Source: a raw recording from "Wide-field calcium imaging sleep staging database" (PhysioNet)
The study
A collection of GCaMP recordings from 12 mice at 16.81 Hz, with each 10 s epoch scored by the authors as wake, NREM sleep, REM sleep or artefact.

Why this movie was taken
It is one recording of many in a sleep-staging database. This minute of mouse Ms2 was picked to hold a change of scored state if there was one, not for what it shows, and may be uneventful. Live widefield imaging of the whole dorsal cortex, front apparently up; single cells are not resolved. The calcium sensor GCaMP brightens when calcium rises. Mid-grey is baseline, white +1.4%, black -1.4%, with one contrast for the whole movie; outside the brain is black. The authors' scores are NREM for 0-30 s and REM for 30-60 s, in 10 s steps, so the timing of any change is coarse. There are 504 frames over 60 s (about 0.12 s apart), each the mean of 2, enlarged 4-fold. The whole-brain mean appears to have been removed, so shared slow waves are hidden and regions can look opposed. Genotype, stimulus and scale are not given.

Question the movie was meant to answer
How is calcium activity patterned across the dorsal cortex over this minute, and does the pattern differ between the scored states?

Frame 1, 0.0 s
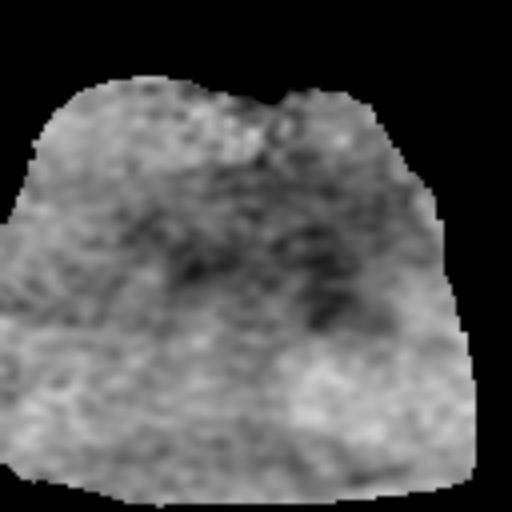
The mouse's dorsal cortex is seen from above, both hemispheres at once: frontal and motor areas at the front, somatosensory areas through the middle, and retrosplenial and visual areas toward the back. GCaMP reports calcium entering neurons as they fire, so each point sums many cell bodies and much local neuropil. In NREM sleep, cortical and thalamic neurons are known to alternate between depolarised, firing up states and silent down states, often travelling as slow waves. In REM, cholinergic drive rises, slow waves weaken and the cortex becomes more wake-like, though not equally in every area. This minute tests whether the regional pattern changes as scored NREM gives way to scored REM.

The cortex is now in scored NREM, and its areas are not equally active. Central cortex on both sides of the midline, probably medial motor and somatosensory areas, sits below baseline, extending further back in one hemisphere. Posterior cortex, probably visual, is above baseline, most clearly behind that extension, as is part of the frontal cortex. Central neurons may be in a local down state while posterior ones fire, but with the shared signal removed, the low areas may only be less active than the average. One frame cannot show whether this is a travelling wave.

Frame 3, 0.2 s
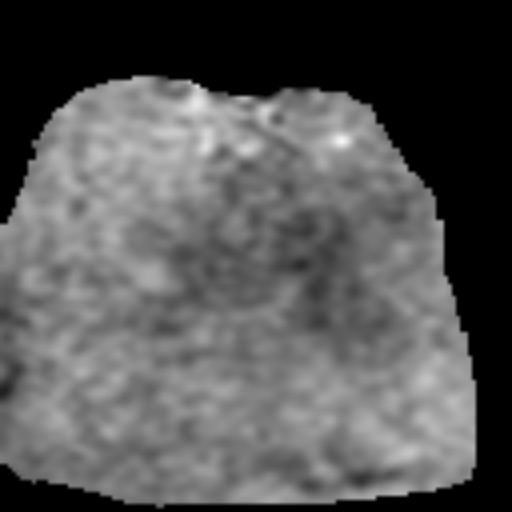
The difference between central and posterior cortex is shrinking within about a quarter of a second, so the cortical areas are becoming more alike. Central neurons recover toward baseline, most in the hemisphere whose low reached less far back. In the other hemisphere, medial motor and somatosensory cortex remains below average. Posterior cortex loses its excess over the same interval, most clearly behind the persisting low.

The low fades largely in place instead of marching across the cortex, which gives little support for a travelling wave here. This speed would fit central neurons leaving a local down state as recurrent excitation and thalamic input restart firing, while calcium clears from posterior neurons after a burst. That remains a guess: with the shared signal removed, a rise in one region can by itself make another look lower. The small spots flickering at the front midline are probably vessel or edge signal, not local firing.

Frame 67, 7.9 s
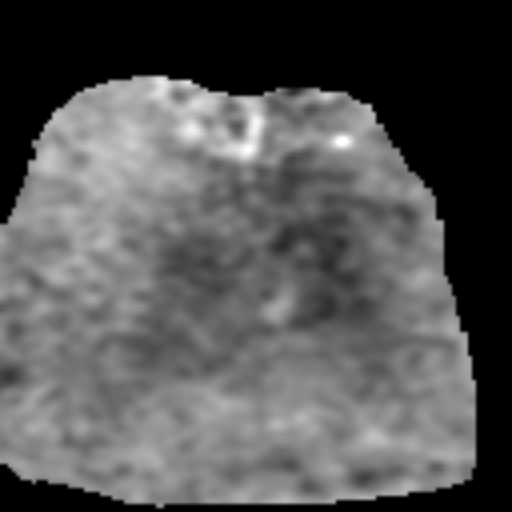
The medial motor and somatosensory areas stay less active than the rest of the cortex through nearly all of this stretch of scored NREM, so their earlier recovery was only a flicker. The central low averages about 0.4% below baseline and is clearly present in nine moments out of ten. It lifts for single moments, as at 1.6 s, eases for about half a second around 4.1-4.4 s, and is strong again by 7.9 s. The areas around it change more. Visual cortex keeps its excess until about 1.8 s, then loses most of it within about half a second as frontal cortex rises on both sides at 2.4-3.0 s. By 7.9 s frontal cortex is above baseline mainly in one hemisphere, while in the other the low reaches forward into it. The partner areas therefore come and go around a lasting low.

Low excitability or weak thalamic drive lasting seconds would fit the somatomotor neurons better than separate pauses. Relative to a hidden mean, the low could equally reflect stronger firing elsewhere. In common GCaMP6 mice the cortical signal takes roughly 0.14-0.5 s to fall by half (PMC4177405), so a change that comes and goes within one 0.12 s moment is unlikely to be firing alone.

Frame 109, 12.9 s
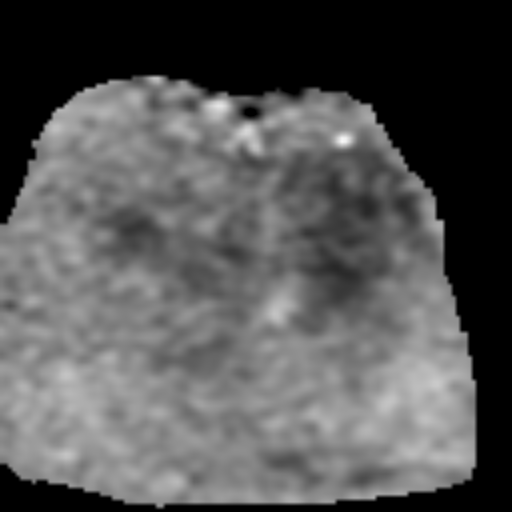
Medial somatomotor cortex keeps its low almost without a break until about 11 s of scored NREM, then the pattern reorganises within about a second. While the low lasts, it extends further back in the less favoured hemisphere, and frontal cortex is raised on both sides for most of the time from about 8.2 s, clearly so at 10.4 s. By 12.0 s the low has weakened, leaving faint lows further back on both sides of the midline. At 12.9 s it is strong again in the hemisphere where it reached forward before, now further to the side and into frontal cortex; the other hemisphere has only a smaller, more lateral patch. Frontal cortex has lost most of its excess, and posterolateral cortex, probably visual, is above average on both sides.

Single down states usually last a few hundred milliseconds, so a low lasting several seconds is more likely a slower bias in regional excitability, perhaps with pauses hidden inside it. The swap of a frontal for a posterior partner suggests that activity elsewhere shifts along the front-to-back axis while somatomotor cortex stays low. The unequal return suggests callosal coupling does not hold the hemispheres in lockstep.

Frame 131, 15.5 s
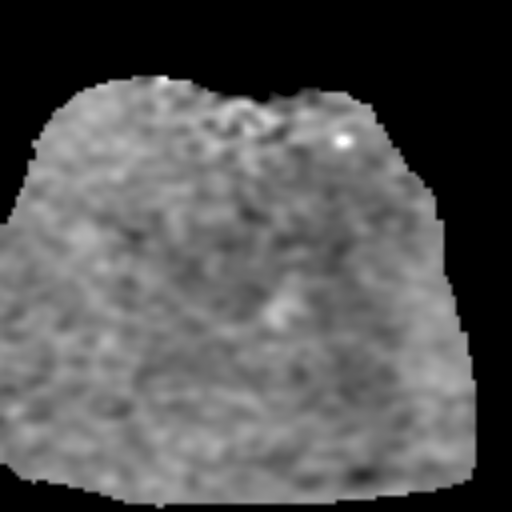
The favoured hemisphere's somatomotor low persists in scored NREM while its partner areas change. Its forward, probably motor, part stays about 0.5% below baseline until near 15 s. The weakening at 13.4 s is brief, and the low is back in the same hemisphere by 13.7 s, with weaker involvement of the other. Visual cortex loses its excess first behind the favoured hemisphere, by 13.4 s, and then more gradually behind the partner after about 14.2 s. Frontal cortex of the partner hemisphere regains its excess by about 14.8 s. The low is still deep on both sides at 15.4 s and faint one moment later at 15.5 s.

A full swing in about 0.12 s is hard to explain by firing alone, because GCaMP clears more slowly than that. The focus near the midline carries a faint ripple near 3.3 times a second, about 0.1% in size, probably from breathing or the pulse, and other fast noise. The single-moment swings therefore say little about pauses; the one-sided low and the staggered visual loss, which last longer, are the safer neuronal signs. The small midline patch that stays brighter than its surroundings flickers together with the neighbouring cortex, so motion or pulsation probably affects both.

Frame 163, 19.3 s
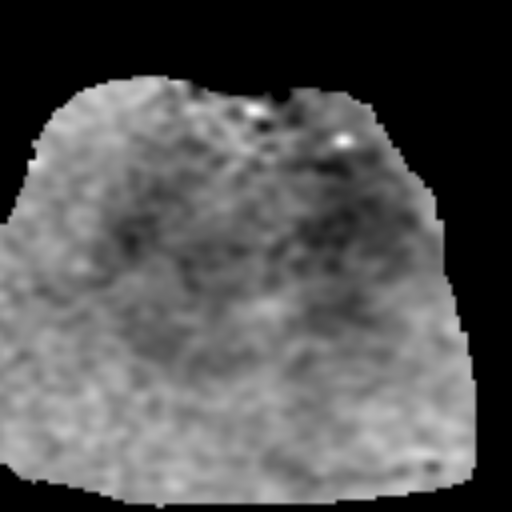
The somatomotor cortex deepens twice on both sides in scored NREM, with the favoured hemisphere's forward part never fully recovering between. GCaMP falls on both sides of the midline at about 16.0-16.4 s and has largely recovered centrally by 16.8 s, leaving faint paired lows further back. For the next second or more the central cortex is near average, but the forward, probably motor, part of the favoured hemisphere stays about 0.4% low. From about 18.8 s both hemispheres deepen together, further to the side and forward, and by 19.3 s the low is again stronger in the favoured one, while posterior cortex rises above average.

Faint lows further back also accompanied the weakening at 12.0 s, so my early view that the lows simply fade in place looks too firm. Reduced firing may pass backward, as NREM slow waves often do in other recordings, or posterior medial neurons may just recover later. The paired deepening probably reflects callosal or shared thalamic coupling, and the leftover low in one hemisphere suggests that depth is set separately on each side.

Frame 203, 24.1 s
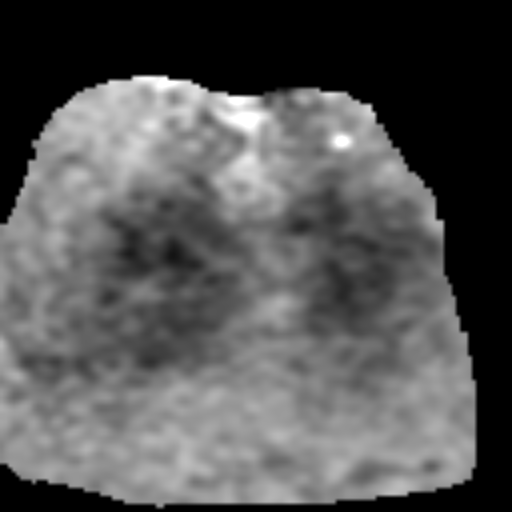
The somatomotor cortex of both hemispheres settles into a deeper, longer low in scored NREM, and the low shifts backward while it lasts. After a partial recovery at 20.2 s, GCaMP falls again, first in the previously favoured hemisphere at 20.9 s, and is deep on both sides by 21.7 s. It stays low to 24.1 s and is deepest at about 22-23 s. Frontal cortex, included in that hemisphere's low at 21.7 s, has mostly recovered by 24.1 s. In the other hemisphere the low spreads back from about 22 s and is the broader of the two by 24.1 s, though not the deeper, so the earlier one-sided bias is not fixed.

This strengthens the case for anterior areas recovering before posterior ones. The drift takes about two seconds, whereas single slow waves usually cross mouse cortex in a few hundred milliseconds, so successive pauses or a slow change in excitability are likelier. Blood-volume changes could also contribute at this pace. Medial frontal cortex rises at the midline by 24.1 s, but nearby vessels make its neuronal origin uncertain.

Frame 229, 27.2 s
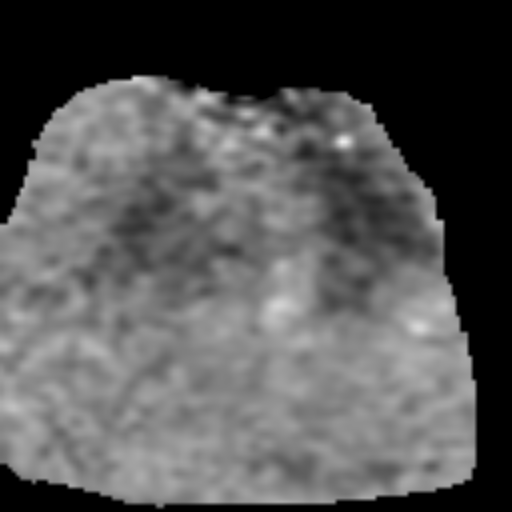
The somatomotor cortex of one hemisphere comes out of the long low well before the other, still in scored NREM. The hemisphere with the broader low recovers first: its GCaMP rises from about -0.6% at 24.1 s to about -0.3% by 24.6 s and stays there for most of the next second. The favoured hemisphere only eases to about -0.5%; its near-clearing at 25.6 s lasts a single moment. From 25.6-26.1 s both sides are low again, and they ease together by 26.7 s. By 27.2 s the low is mainly in the favoured hemisphere, toward lateral and frontal cortex. Frontal cortex of the partner hemisphere peaks at about 24.7 s and then loses most of its excess by 27.2 s.

The final low starts further forward than the one before, which again fits anterior neurons falling and recovering before posterior ones. Paired falls with separate recovery suggest shared callosal or thalamic input helps start the lows, while local recurrent excitation sets when each side resumes firing; this is a guess. Posterior cortex loses its modest excess at about 24 s, as frontal cortex rises, so the frontal and posterior partners again trade places. Nothing yet departs clearly from the earlier NREM pattern.

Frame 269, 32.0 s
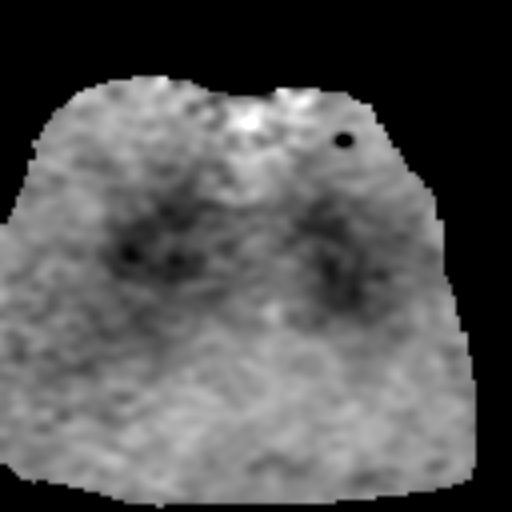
Somatomotor cortex stays less active than average as the score changes from NREM to REM at 30 s, and the favoured hemisphere's low shifts backward around that time. The low is weak at 28.0 s in the favoured focus but never clears in the rest. Near 30.4 s that focus falls from about -0.4% to -0.8% and stays there for over a second and a half, while the forward part of the same hemisphere eases. Frontal cortex there leaves the low and rises above baseline only at about 31.6 s. By 32.0 s the two hemispheres are nearly matched. Medial posterior cortex, probably retrosplenial and visual, has been modestly above average since about 28 s, although posterolateral cortex behind the other hemisphere's low is weaker.

In other mouse recordings, retrosplenial and occipital activity grows over the 20 s before REM onset (PMC9653484), so rising cholinergic and thalamic drive could be shifting the balance backward. That is a guess: similar maps, including the medial posterior excess at about 21-24 s, appeared in scored NREM, and stronger firing elsewhere could lower somatomotor cortex only relatively. The frontal spot that turns dark within about half a second near 28 s is probably vascular or optical.

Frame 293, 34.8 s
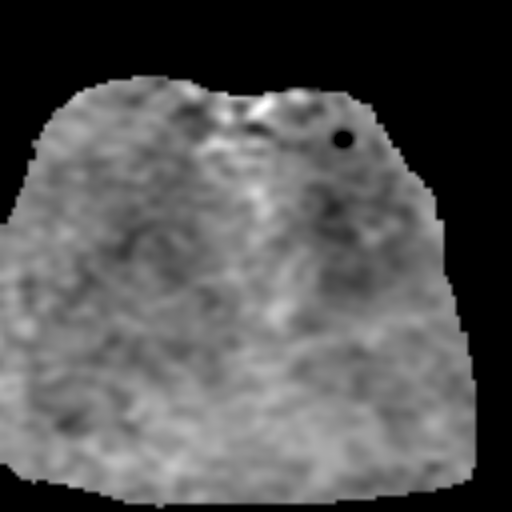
The somatomotor cortex stays less active than average through the first seconds of scored REM, but its low slowly shallows and moves. Both hemispheres are low at 32.4 s, renewed at 33.9 s and fading by 34.8 s. In the less favoured hemisphere the low reaches backward until about 33.4 s, then is renewed further forward. In the favoured hemisphere it moves toward frontal cortex by 34.4 s and outlasts its partner, so the symmetry I suggested as a possible REM change did not last.

Forward renewal and unequal recovery both occurred in scored NREM, so the network that lowers somatomotor activity seems to carry on into early REM. Slow-wave-like pauses do occur in some sensory and motor areas during REM in other mouse recordings, but similar widefield calcium patterns in sleeping mice did not follow the EEG slow waves (PMC9653484), so the link is only a guess. Lower somatomotor excitability, or stronger firing elsewhere, could look the same. Retrosplenial cortex keeps a modest, steady excess, while visual cortex to either side returns to average by 34.8 s, giving no support yet for a REM rise. Medial frontal cortex has begun to rise since about 31 s, though its signal may be mixed with that of the large midline vein.

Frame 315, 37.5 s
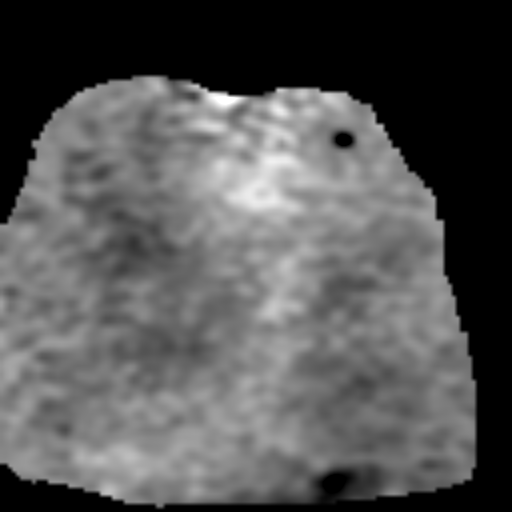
The somatomotor cortex changes its lopsidedness during scored REM: neurons in the previously favoured hemisphere recover toward average, while the other hemisphere stays low. The favoured side recovers from back to front this time. Its posterior, probably somatosensory, part is near average by about 35.3 s, while its forward part is still about 0.4% low and climbs over the next two seconds, passing above average by 37.5 s. This reverses the front-first recoveries of scored NREM. The partner holds about -0.45% throughout. Its frontal cortex, above average through NREM and early REM, loses that excess between about 33.5 and 35.3 s and does not regain it here.

Medial frontal cortex, probably secondary motor and anterior cingulate, climbs further, most clearly from about 36 s, and is broadest by 37.5 s. Its spread beyond the vessel strip makes a neuronal contribution more plausible than at 24.1 s, though not certain. The balance among frontal areas has therefore moved toward the midline and the favoured side. Posterior cortex behind the recovering side falls below average, so a visual REM rise still lacks support. The dark patch growing at that side's back edge is probably vascular or optical; arterioles dilate slowly over tens of seconds in mouse REM (PMC7758068), which could also bias nearby cortex.

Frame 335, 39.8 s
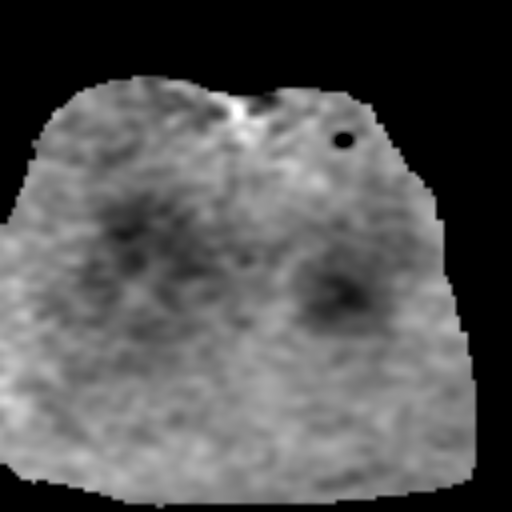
The somatomotor cortex shows its weakest differences of the minute so far in scored REM, while the front of the brain stays relatively active. Until 39.7 s the favoured hemisphere's focus drifts only slowly from about -0.2% to -0.3%, and the partner keeps a steady low of about -0.45%. Medial frontal cortex holds most of its excess, about 0.5%, and the forward and lateral frontal cortex of the favoured hemisphere, probably motor, stays above average and rises further. Motor and cingulate neurons on that side may be firing more, although the midline vein could contribute to the medial part.

In the last moment, 39.8 s, GCaMP dips in both hemispheres together and the medial frontal excess shrinks. This is one moment of 0.12 s, and similar one-moment dips have come and gone in the favoured focus before, as at 15.4 and 32.8 s. It is therefore not yet evidence of a slow-wave-like pause, and fast pulsation or noise near the midline could produce it.

Posterior cortex on the favoured side returns toward average after the back-edge patch fades, so its earlier reduction may have been partly vascular.

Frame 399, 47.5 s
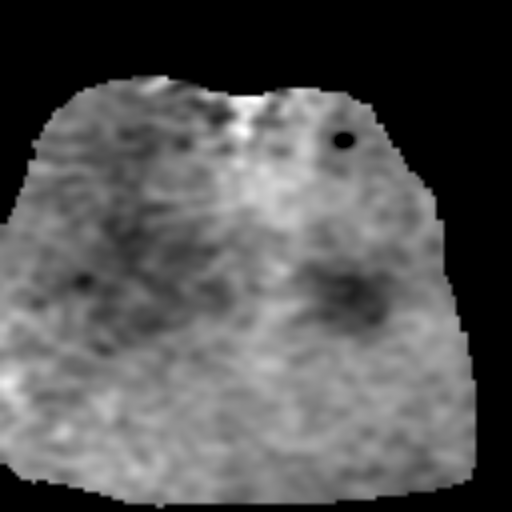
The somatomotor cortex becomes clearly less active again in scored REM, by a gradual slide and not by a lasting drop at 39.8 s, which was over in a moment. Both hemispheres sink together to about -0.75% at 42.2 s. They then part: neurons in the favoured hemisphere climb back close to average at about 43.2-44.8 s and fall again to a compact focus, probably somatosensory cortex, by 46 s. The partner stays at about -0.6 to -0.8% throughout and its low spreads into frontal cortex, which sinks to about -0.35% by 45 s. A slow loss of excitability or sensory thalamic drive fits this pace, and motor cortex is suppressed in REM in other mouse recordings (PMC9653484), but absorption by rising blood volume could also contribute.

Medial frontal cortex regains its excess: a narrow midline strip until about 42.5 s, which could be venous, gives way to a stronger rise, broad on both sides by 45.0 s, that lasts to 47.5 s. That spread suggests firing in secondary motor and cingulate neurons, but blood volume could contribute. Posterior cortex is only modestly above average, so a strong retrosplenial or visual REM rise remains unsupported.

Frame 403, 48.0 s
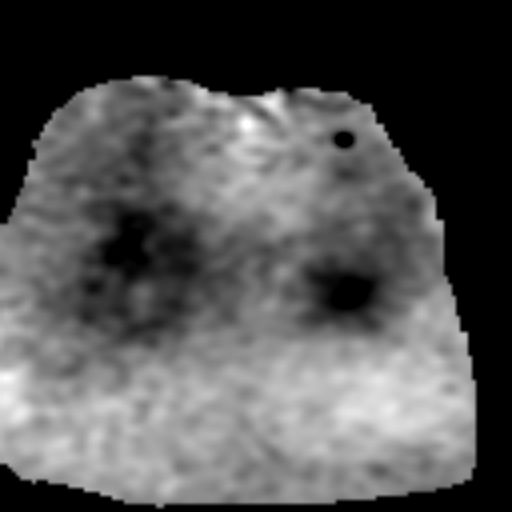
The somatomotor cortex drops sharply in both hemispheres together in scored REM, on top of the low it already held. Its neurons change little until 47.7 s, then within about a quarter of a second GCaMP falls from about -0.7% to -1.1% on both sides: in place at the favoured hemisphere's compact focus, and in the partner most deeply toward the front of a broader, patchy low. Unlike the dip at 39.8 s, it holds for more than one moment.

The paired timing suggests callosal or shared thalamic input withdrawing excitation, and the speed argues against blood volume as the main cause. Whether this is a brief pause or a step into a deeper state cannot yet be told.

Visual cortex rises over the same interval, by about 0.5% behind the favoured focus, the largest such step so far, and less behind the partner. Mean removal would lift all areas equally, yet medial frontal cortex weakens slightly and retrosplenial cortex gains only about 0.1%, so visual neurons may really be firing more. A burst of pontine and thalamic drive to occipital cortex, as described in mouse REM (PMC9653484), could produce it, but nothing here measures that drive. Weaker opposition of the same kind occurred in scored NREM, so it is not REM-specific by itself.

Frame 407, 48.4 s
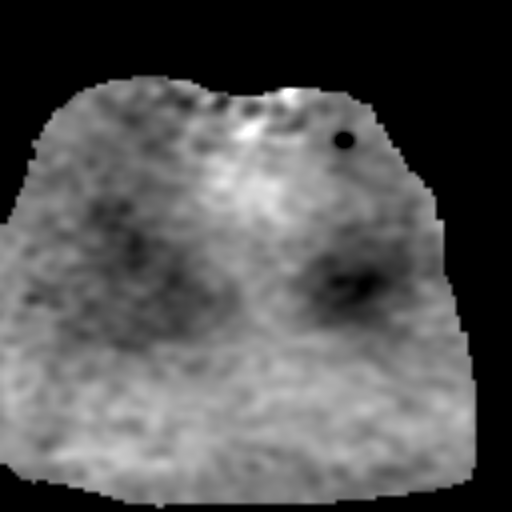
The two hemispheres part company after their shared drop: the partner begins to recover within half a second, while the favoured focus stays down. In the partner, GCaMP climbs from about -1.15% at 48.0 s to -0.9% at 48.3 s and reaches its level before the drop only at 48.4 s, with its forward part recovering most. The favoured focus remains between about -1.2% and -0.9%, still well below where it was before the drop. The fall was therefore not a brief pause shared by both sides; in the favoured hemisphere it looks more like a step to lower activity.

Recovery on one side only suggests that shared callosal or thalamic input starts such falls, while local recurrent excitation and local thalamic input decide how long each side stays down. This is a guess. Visual cortex keeps about 0.6% behind the favoured focus until 48.3 s and then loses about half of it in the last moment, as medial frontal cortex brightens on both sides of the midline. Both of these changes, and the last part of the partner's recovery, rest on that single moment, so they are too brief to be read as new firing patterns.

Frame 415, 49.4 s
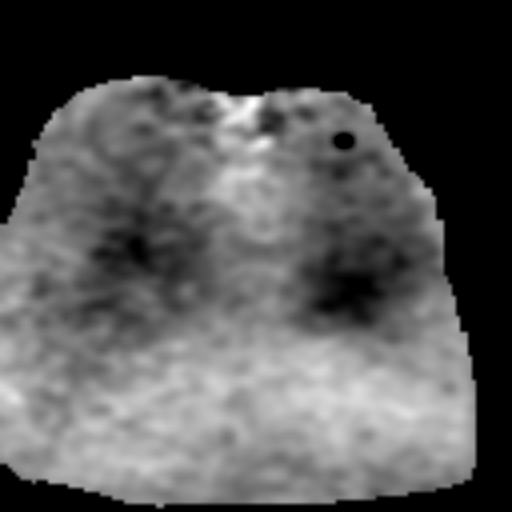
The somatomotor cortex stays in its deeper low in scored REM, and in the favoured hemisphere the low spreads forward. Its focus holds at about -1.0 to -1.15% throughout, without a second fall from a recovery. Reduced activity extends to the side and into frontal, probably motor, cortex, where GCaMP sinks from about -0.1% at 48.4 s to nearly -0.6% by 49.4 s. The partner is back near -0.9% by 48.5 s and changes little, so its recovery at 48.4 s was mostly a flicker. A second at this level is longer than a single down state usually lasts, so lasting withdrawal of excitation is likelier than one pause, although closely repeated pauses blurred by the slow sensor could look the same.

Posterior cortex on both sides and across the midline, probably visual and retrosplenial, is above average from 48.5 s and climbs to about 0.65% behind the favoured focus. Mean removal could contribute as frontal cortex sinks, but medial frontal cortex falls over the same interval from about 0.45% to 0.3%, so a real posterior increase is plausible. This is the best support yet for a REM-like backward shift, though only for a second. The medial frontal brightening at 48.4 s did not last.

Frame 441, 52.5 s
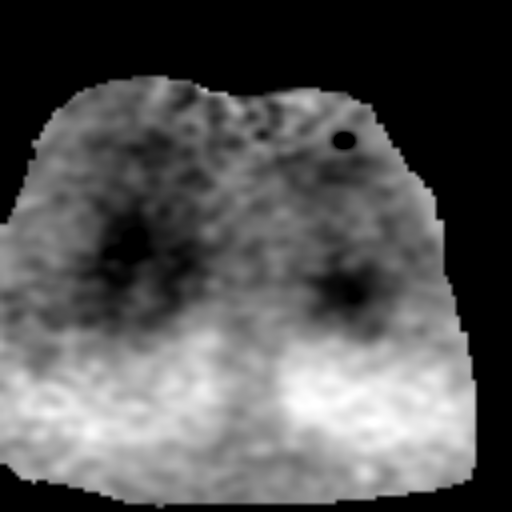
Relative activity in scored REM passes from medial frontal to visual cortex, and visual cortex then reaches its highest level so far. Between about 50.5 and 51.1 s medial frontal cortex loses nearly all the excess it had held for most of the previous 15 seconds, while visual cortex rises from about 0.65% to 0.9% behind the favoured focus and by a smaller step behind the partner. Visual activity then stays high to 52.0 s, although the favoured somatomotor low has eased from about -1.0% to -0.7%, and reaches about 1.05% at 52.5 s. Because visual cortex stays high while that low eases, mean removal is unlikely to explain it all. Cholinergic and thalamic drive to visual cortex is a plausible cause. Retrosplenial cortex near the posterior midline keeps a modest, steady excess of about 0.3% and does not join the rise, although the large midline vein could mask it.

Somatomotor neurons remain in a deep low. The partner's near-clearing at 50.5 s lasts a single moment; otherwise it deepens to about -1.1% by 51.4 s and scarcely eases afterwards. The favoured side eases from about 51.7 s and falls again by 52.5 s. The hemispheres thus share the low while its depth varies separately, and both frontal lobes sink with them, so the balance now clearly favours posterior areas.

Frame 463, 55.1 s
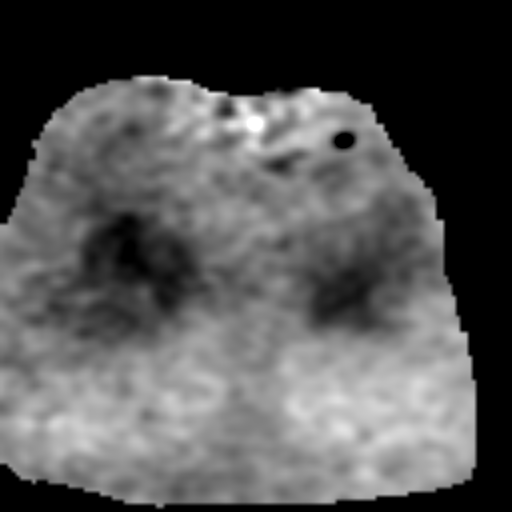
Visual cortex reaches the peak of its rise in scored REM while somatomotor cortex is at its lowest, and the frontal lobe then recovers abruptly. At 53.3 s visual cortex stands at about 1.25% behind the favoured focus and 0.9% behind the partner, and the partner's somatomotor low reaches about -1.35%. The partial lifts at 53.0 and 53.8 s are small ripples on this low, mostly in the favoured hemisphere, and somatomotor cortex never comes near average. A lateral frontal area of the favoured hemisphere, probably motor, deepens with it to about -1.0%, which suggests neurons linked by motor-sensory connections lose drive together.

Visual cortex declines slowly from about 54.2 s. Then at about 55.0 s the lateral frontal area climbs from about -0.6% to near -0.1% within roughly a quarter of a second, and anterior frontal cortex rises well above average, while both central lows stay deep. Frontal recovery ahead of somatosensory areas resembles several lows of scored NREM. Visual cortex drops faster in the same quarter second, which mean removal could partly produce as frontal neurons resume firing. The slower decline before it suggests that a surge of thalamic or cholinergic drive was already waning, but that is a guess.

